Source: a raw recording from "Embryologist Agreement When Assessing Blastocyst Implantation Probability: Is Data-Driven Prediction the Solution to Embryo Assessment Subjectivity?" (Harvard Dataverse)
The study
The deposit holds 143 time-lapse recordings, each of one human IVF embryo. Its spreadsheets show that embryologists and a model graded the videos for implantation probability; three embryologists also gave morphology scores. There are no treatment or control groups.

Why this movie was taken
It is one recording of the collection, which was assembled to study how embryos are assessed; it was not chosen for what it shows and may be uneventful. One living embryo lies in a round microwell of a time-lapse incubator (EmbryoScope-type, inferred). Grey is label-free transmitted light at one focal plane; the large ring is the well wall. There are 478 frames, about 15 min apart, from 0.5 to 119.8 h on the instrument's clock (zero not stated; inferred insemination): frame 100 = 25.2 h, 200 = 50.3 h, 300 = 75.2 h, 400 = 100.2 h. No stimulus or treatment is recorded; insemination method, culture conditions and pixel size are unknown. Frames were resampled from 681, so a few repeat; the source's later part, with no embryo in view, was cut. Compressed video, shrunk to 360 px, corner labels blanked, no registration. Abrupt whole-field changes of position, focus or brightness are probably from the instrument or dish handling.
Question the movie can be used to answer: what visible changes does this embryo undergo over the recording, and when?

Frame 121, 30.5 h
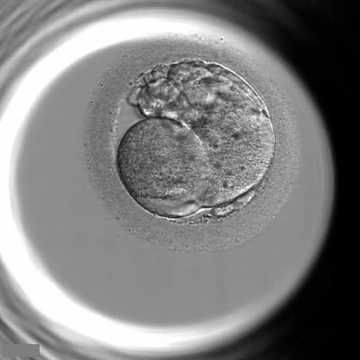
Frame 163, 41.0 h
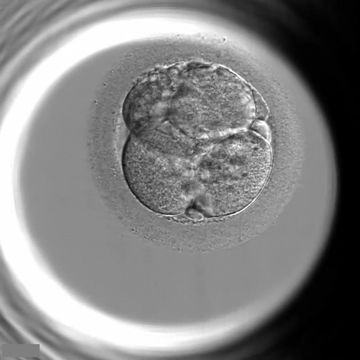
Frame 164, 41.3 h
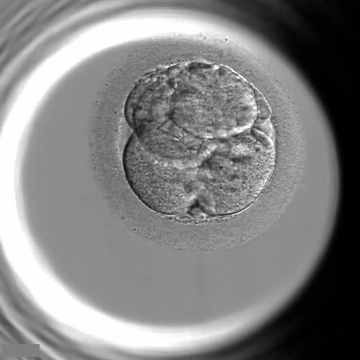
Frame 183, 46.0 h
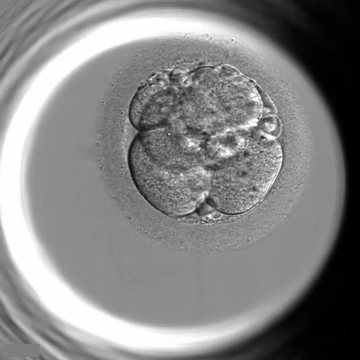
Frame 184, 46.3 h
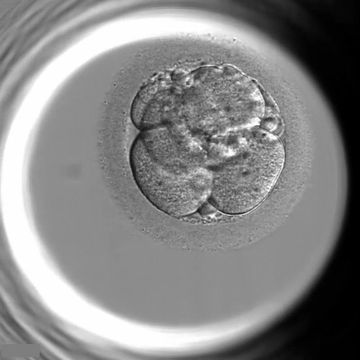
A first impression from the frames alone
The cells left out of the morula lie at the pole where fragmentation was concentrated three days earlier. Seen: the fragment cluster gathers at the upper pole by 30.5 h, small bodies remain there at 41 to 48 h, small cells or fragments fill the upper gap by 61.5 h, and a cap of excluded cells occupies that pole at 92.3 to 100.3 h. Small bodies against the opposite zona persist over much of this time, which suggests the overall orientation did not flip. Known: cells and fragments can be excluded from human morulae. Inference: exclusion may be inherited from the fragmenting territory, through damaged descendants or fragments that block contacts, rather than decided at compaction.

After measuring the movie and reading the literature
Left-out morula cells share the early fragments' side
In one human embryo, the thickest group of cells left out when the others packed together on day 4 lay on the side where cell fragments gathered on day 2, but most fragments had left view, other cells were left out elsewhere, and no link between the two is shown.

Two tests that the idea needs could not be run: following a lineage from the fragmenting cell to the left-out cells, and comparing angles over many embryos. The one fair comparison with another movie came out against it.

Human embryos often shed membrane-bound fragments in early cleavages, and many leave some cells outside the mass when they compact. The first reader proposed that here the second event is inherited from the place of the first.

The coarse geometry is real, in one embryo. Fragments burst out during the first cleavage (28.5 h) and covered the upper pole by 30.5 h. A cap of left-out cells lies across that pole from about 89-91 h to 103 h. The zona turned only 1-2 degrees between those stages.

The continuity is not there. At the second cleavage, 38.5-39.3 h, most of the fragment layer left view within three frames and full-size blastomeres took the pole. Texture fell there, but also at the bottom, and rose at the sides, so resorption, sideways movement and loss of focus cannot be told apart. By eye, the centre of the pole was an empty gap from 53 to 58 h. Of two cap cells tracked backward, one leads to an ordinary blastomere at 51 h and the other is credible only to about 76 h; neither leads to a fragment. The rim pattern holds between cleavages but not across the second and third.

Nor is exclusion special to that pole: only one of three peripheral groups lies inside the fragment arc. With random orientation the cap centre would fall in that arc about 36% of the time and the whole cap 12.5% (arithmetic on angles read by eye). The cap later flattens into or against the wall, so final exclusion is unproven. In favour of a local history, the upper cells divided about 3 h late.

No projection or averaging was used in the movie, but one focal plane hides cells above and below and could make a lobed mass look like a separate cap. Compression and shrinking blur small fragments. Drift and repeated frames do not explain the geometry.

The other movies give 0 of 3 repeats, of which one is a fair test. The record does not discuss this and the paper could not be opened. The nearest paper opened, PMC9883889, already reports common cell exclusion and links it to irregular division; fragment resorption is also known. What is left is one co-location with untested cause. Ordinary partial compaction is most likely, about 70%; inheritance from the fragmented territory about 18%.

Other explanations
A. Inheritance from the fragmented territory (damaged descendants, or fragments blocking contacts). For: same pole (whole cap inside the arc, 12.5% by chance), late third cleavage, small bodies at f246-298. Against: most fragments gone from view by 39.3 h, gap at 53-58 h, 2 of 3 left-out groups elsewhere, rim pattern not held across cleavages, no match in JEDB_1197. A 3 h spread in the third cleavage is common in human embryos (established knowledge, not tested here). About 18%.

B. The cap consists largely of old fragments. For: the top body is small and granular, followed acceptably only to about f302. Against: the left cap cell tracks to a full-size blastomere and the cap flattens into or against the wall. About 6%, but possible for a minority of bodies.

C. Exclusion apparent only from one focal plane. For: single plane, side cells rejoin, cap flattens later. Against: a clear boundary for about 13 h. About 6%.

D. Image artefact (drift, well move, repeated frames). Frames shifted about 30 px in x with the well; the zona turned 1-2 deg; only frames 174 and 371 duplicate a neighbour. Rejected.

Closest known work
Nearest: PMC9883889 (passages opened). Of 281 morulae 29.5% excluded cells, 12.5% extruded, 12.5% both; excluding embryos had more irregular and chaotic divisions, and the authors suggest such cells may fragment or become excluded. Same: exclusion pattern and proposed early-cleavage origin. Differs: no angular comparison in the passages read. Left as new: only one embryo's co-location of fragment pole and thickest excluded group, cause untested.

PMC8836137 (review, passages opened): fragments can be reabsorbed; fragments or blastomeres are excluded at compaction; fragments may distort division planes and cause abnormal compaction. Differs: no same-pole tracking in the passages read.

PMC10772106 (passages opened): 24% of blastocysts came from morulae with excluded cells; links abnormal cleavage to partial compaction. Differs: no position.

PMC5575028 (passages opened): excluded cells carry chromosome losses traced to abnormal early mitoses. Differs: genetic, not spatial.

PMC6077517 (passages opened): heavily fragmented embryo pushed fragments aside, reached blastocyst and live birth. Differs: no excluded-cell angle.

PMC10875028 (not opened; search extract only): review on fragmentation and DNA elimination.

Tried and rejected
Automatic tracing of the inner mass boundary failed: the path jumped between edges and the cap share swung from 0.15 to 0.49; discarded, so arcs and 'thickest' are read by eye. Rim-profile correlation: zero-lag r 0.05 between f121 and f396, and no hold across cleavages; it neither supports inheritance nor proves that the embryo kept still inside the zona, and it is affected by new cell edges. The local-variance metric did not register the gap visible by eye. Tracking of the top cell before f302 rejected as proof of identity. My first wording, that chance overlap was 'very likely', was too strong and is replaced by the arithmetic in best_explanation.

